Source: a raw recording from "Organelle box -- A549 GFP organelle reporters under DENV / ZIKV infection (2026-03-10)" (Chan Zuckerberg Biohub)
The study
Live human A549 lung adenocarcinoma cells, each well carrying one GFP-tagged organelle marker, were imaged in 3D every 6 h on a spinning-disk confocal in two uninfected wells, a Dengue-infected well and a Zika-infected well. The collection allows organelles to be compared across these conditions.

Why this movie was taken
It is one of 32 uninfected control fields with this marker (wells A1 and B1; this one is B1), not chosen for what it shows, and may be uneventful. Left: GFP-tagged NPM1, a nucleolus marker, as a maximum projection that may not span the cells' whole depth, reduced in size and shown with gamma 0.7 and fixed contrast; the brightest parts can saturate, so grey level is not proportional to intensity. Right: label-free phase, one plane, reconstructed from brightfield. 0.353 µm per pixel. Only 4 frames, at 0, 6, 12 and 18 h after the first frame; cells can move, divide or detach unseen between them. No correction for bleaching, drift or focus was added. Fields of one well may overlap and are not independent replicates.

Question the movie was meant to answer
Without virus, what do the NPM1 signal, cell shape and cell number look like over 18 h, and does anything change, as a baseline for the infected wells?

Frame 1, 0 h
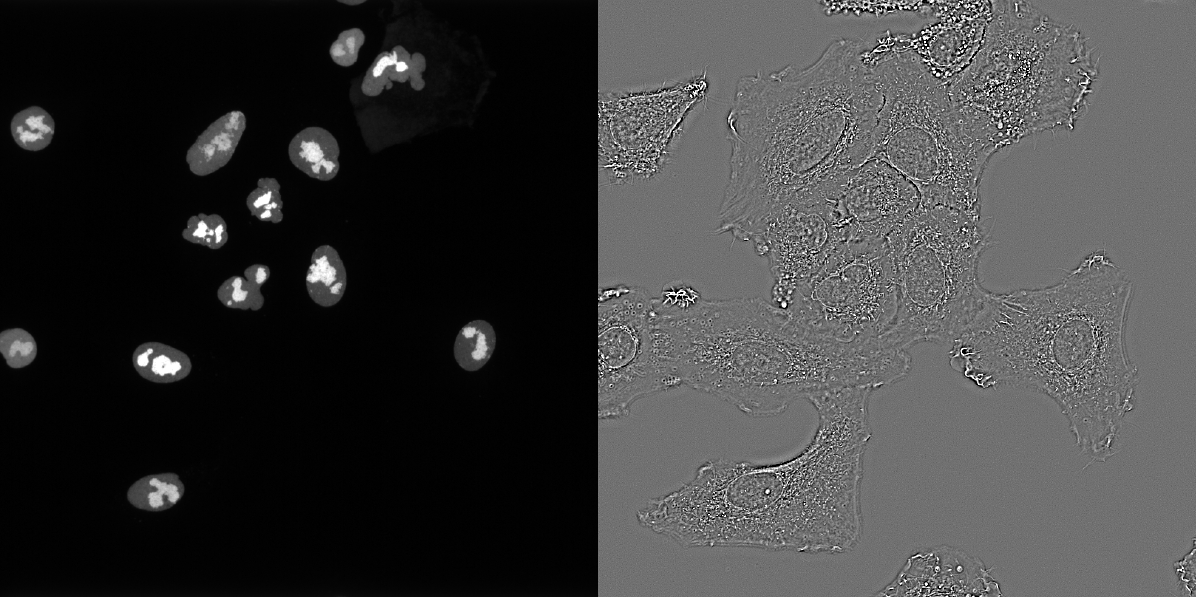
These A549 cells are running ribosome production, and GFP-NPM1 marks where its later steps occur. NPM1 pentamers bind rRNA and arginine-rich proteins to form the nucleolus's liquid-like outer granular component, where pre-ribosomal subunits mature around inner sites of rRNA synthesis [PMC4786410]. NPM1 also exchanges with the nucleoplasm. In other work, blocking rRNA synthesis rounds nucleoli [PMC10513380], stress releases NPM1 into the nucleoplasm [PMC5133708], and mitosis disperses it; these uninfected cells set the baseline for asking whether Dengue or Zika disturbs that balance.

The roughly 14 nuclei in view, some cut by the edge, all appear to be in interphase: each concentrates NPM1 in one to several nucleoli over a dimmer nucleoplasmic pool. The balance varies between cells. Most full-view nucleoli are 4 to 7 times brighter than their nucleoplasm. One large elongated nucleus in the island has dim, ragged nucleoli (about 3 times), and two others have weak contrast (2.5 times) over a bright nucleoplasm; one of these lies in a retracted, blistered cell at the island's upper edge. Irregular, lobed nucleoli fit active synthesis but do not measure it.

The cells are mostly spread and subconfluent, with a central island bordering open substrate. Most nuclei are smooth ovals, but three in the island and one at its upper edge are lobed. Two of the island's lobed nuclei are small and equal in size, perhaps recent sisters. The upper cell also carries faint cytoplasmic NPM1. A recent, perhaps faulty, mitosis would explain both its lobes and its unimported NPM1; a leaky envelope or high expression is the alternative. Abnormal nuclei therefore occur without virus.

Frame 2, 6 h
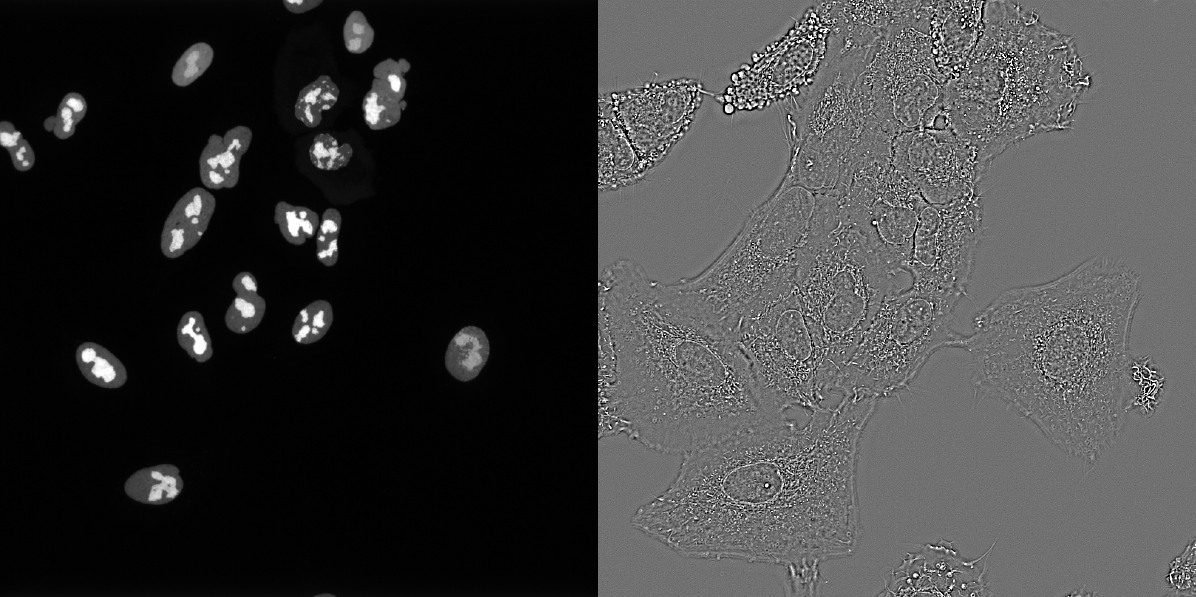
The clearest change is that two neighbouring cells at the top of the island are probably rebuilding nucleoli after division. Both nuclei now scatter small NPM1 foci around larger nucleoli, and both cells carry faint cytoplasmic NPM1. In other work, mitosis disperses NPM1, and new nuclei gather nucleolar components through prenucleolar bodies into G1 as rRNA synthesis resumes [PMC9576876]. Mitosis itself fell unseen between frames; nucleolar stress could also produce foci, but the matched neighbours favour sisters, and similar pairs occur in other uninfected fields.

About 19 nuclei are visible, including edge fragments, up from 14. The single nucleus near the left edge has become two in adjoining cells, probably by division, and the body of the island holds about ten nuclei where it held seven, so more than one cell probably divided there; migration into view also contributed. The deeply lobed upper cell has lost its cytoplasmic NPM1 while its nucleus stays lobed, which fits completed re-import after mitosis better than a lasting leak.

The isolated cell right of the island has loosened its nucleolus: NPM1 there is dimmer and diffuse-edged, and nucleolar contrast has halved from about 6 to 3 times the nucleoplasm in an intact, slightly larger nucleus. Preparation for mitosis or altered rRNA synthesis could do this.

The island has rearranged as cells migrated. The bilobed nucleus persists with compact nucleoli. A retracted, blistered cell is now fully in view beyond the island's upper left, and another remains beside the lobed cell; both keep discrete nucleoli, but with weak contrast over a bright nucleoplasm.

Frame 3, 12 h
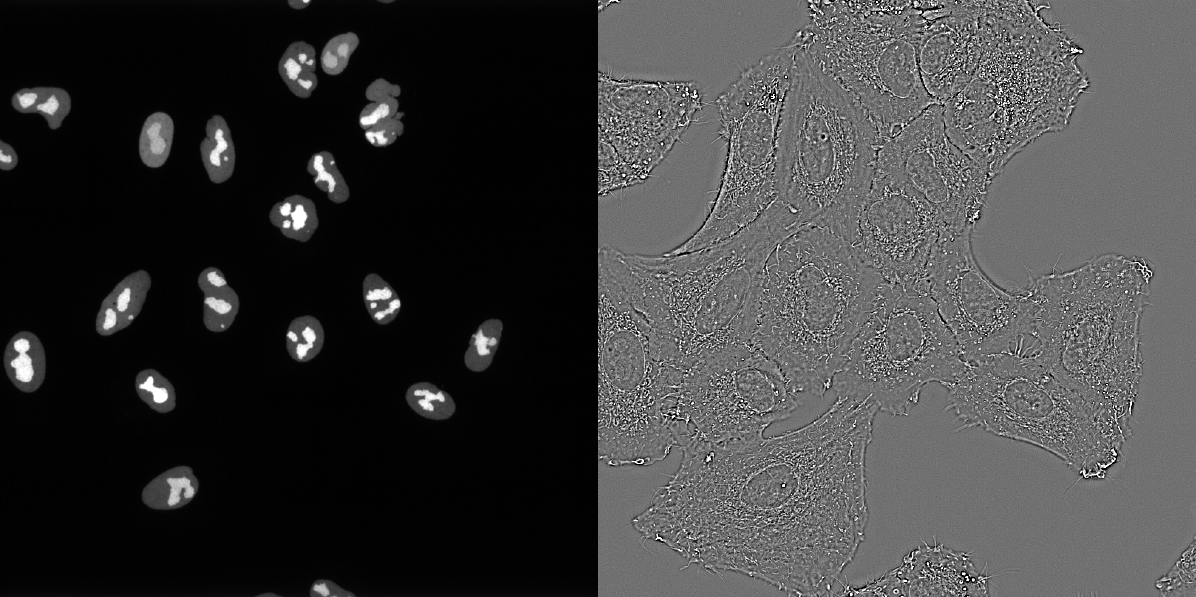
The baseline cells keep dividing and recovering shape. The lone cell to the right of the island has probably divided: where one large nucleus stood, two smaller ones now sit in adjoining cells, each with compact NPM1-rich nucleoli. Mitosis again fell unseen, but six hours is enough in other work for daughters to rebuild nucleoli as rRNA synthesis resumes. Its fainter, diffuse-edged nucleolus at 6 h may have been loosening before mitosis.

The likely sisters at the top of the island have lost their scattered foci and cytoplasmic NPM1, leaving a few larger nucleoli. That recovery supports early G1 over lasting stress, assuming I matched the moving nuclei correctly.

The retracted, blistered cell apparently spread and joined the island, so its blistering was reversible, probably cortical contraction rather than death. Its nucleus remains intact, with the same weak nucleolar contrast against a relatively bright nucleoplasm, which suggests a stable cell-to-cell difference. The bilobed and deeply lobed nuclei persist.

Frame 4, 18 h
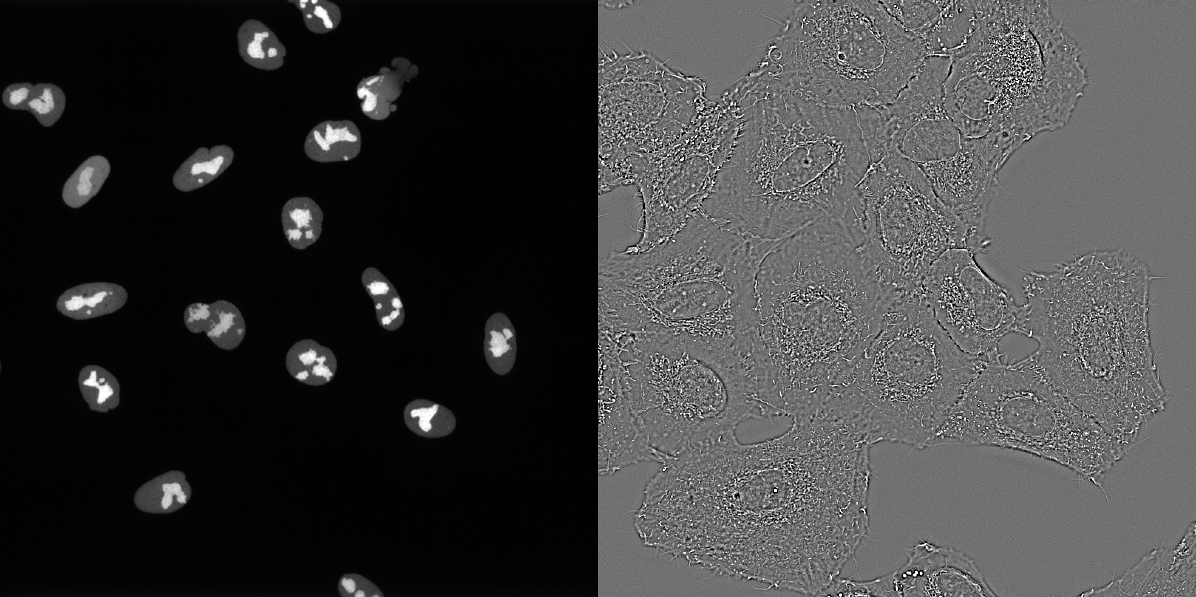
The clearest nucleolar change is in the persistently bilobed nucleus, whose NPM1-rich bodies have become dimmer and ragged, falling from about 6 to 4 times the nucleoplasm. The nucleus itself remains whole, and sharp neighbours argue against focus loss. NPM1 may be loosening before mitosis; in other work it leaves the nucleolus in prophase [PMC9576876], but prophase is brief and altered rRNA synthesis or stress could look similar. Two nearby nuclei also have frayed nucleoli that stay bright, so fraying alone is not diagnostic.

In the elongated nucleus to its left, two nucleoli now appear joined by a bridge. Liquid-like coalescence would explain this, though overlap in projection could mimic it.

The deeply lobed upper nucleus appears to be losing NPM1 from some of its lobes. Its uppermost lobe was already free of nucleoli at 12 h but as bright as the rest of the nucleoplasm; the trailing lobes or fragments are now only about a third as bright as the nuclear body. Local envelope rupture or failed import would do this, and the signal fades gradually toward them. The cell remains spread, which argues against advanced death.

No division is evident. Visible nuclei fall from about 22 to 17, edge fragments included, probably through migration across the edges, since no dying cells appear. The large lower cell has closed against the island, enclosing a small gap. Most nuclei keep compact NPM1, so the uninfected baseline is stable but heterogeneous.

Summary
NPM1 builds the nucleolus's granular component, where ribosomal subunits mature, and exchanges with the nucleoplasm; other work shows that mitosis disperses it and daughters rebuild nucleoli [PMC9576876]. Throughout the movie, most A549 nuclei held compact NPM1-rich nucleoli, often lobed, over a dim nucleoplasmic pool.

At 6 h, two neighbouring nuclei had scattered NPM1 foci and faint cytoplasmic NPM1. Both signs were gone by 12 h, suggesting early-G1 sisters completing nucleolar assembly. The left-edge nucleus had become two by 6 h, and the island's body had gained about three nuclei, so other divisions probably occurred. The isolated cell right of the island lost half its nucleolar contrast by 6 h in an intact nucleus. By 12 h two smaller nuclei with compact nucleoli had replaced it, probably daughters. At 18 h, a persistently bilobed nucleus had similarly dim, ragged nucleoli.

Cells migrated and remade contacts. Blistered cells at 0 and 6 h had apparently respread by 12 h, and the island had joined neighbouring cells by 12–18 h. No mitotic figure was caught, and identities across six-hour gaps are inferred.

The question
The movie answers this partly. Without virus, NPM1 stays mainly nucleolar in all four frames, but the baseline varies: nucleoli differ in number, outline and contrast, and cytoplasmic NPM1 (0 and 6 h), scattered foci (6 h) and dim, ragged nucleoli (0, 6 and 18 h) occur in a few cells. Some nuclei keep weak nucleolar contrast over a bright nucleoplasm for hours, probably a stable cell-to-cell difference. None of these alone should be read as infection. Most cells stay spread; blistering at 0 and 6 h appears reversible. Visible nuclei go from about 14 to 19, 22 and 17, combining probable divisions with movement across the edges, so growth rate is unknown. No death is evident. One field, four frames and saturated nucleoli cannot establish event frequencies or a population trend.

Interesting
1. Nucleolar loosening may precede division. The right-hand cell showed it at 6 h and was probably two cells at 12 h; the bilobed nucleus shows it at 18 h. Another uninfected field showed the same sequence, but in a third a similarly dim, ragged nucleus remained undivided six hours later. Confidence is low to moderate, since altered rRNA synthesis could look similar. Imaging every 5–10 minutes with a cell-cycle reporter and a DNA dye would test the order.

2. Cytoplasmic NPM1 may mark recent mitosis. It accompanied foci in the probable sisters at 6 h and disappeared by 12 h; the lobed upper cell also lost it between 0 and 6 h. Similar pairs in other uninfected fields support this. Confidence is moderate for the sisters, low for the lobed cell. Lineage tracking with nascent-rRNA labelling could separate reassembly from stress.

3. Some misshapen nuclei persist in spread cells: the bilobed one and the upper lobed one last all 18 h. Between 12 and 18 h, lobes or fragments of the upper nucleus became about three times dimmer than its body, so they probably lost NPM1 through a ruptured envelope or failed import after faulty mitosis. The shapes and dimming are clear; the cause is uncertain. Lamin staining, rDNA FISH and a nuclear-import reporter would help.

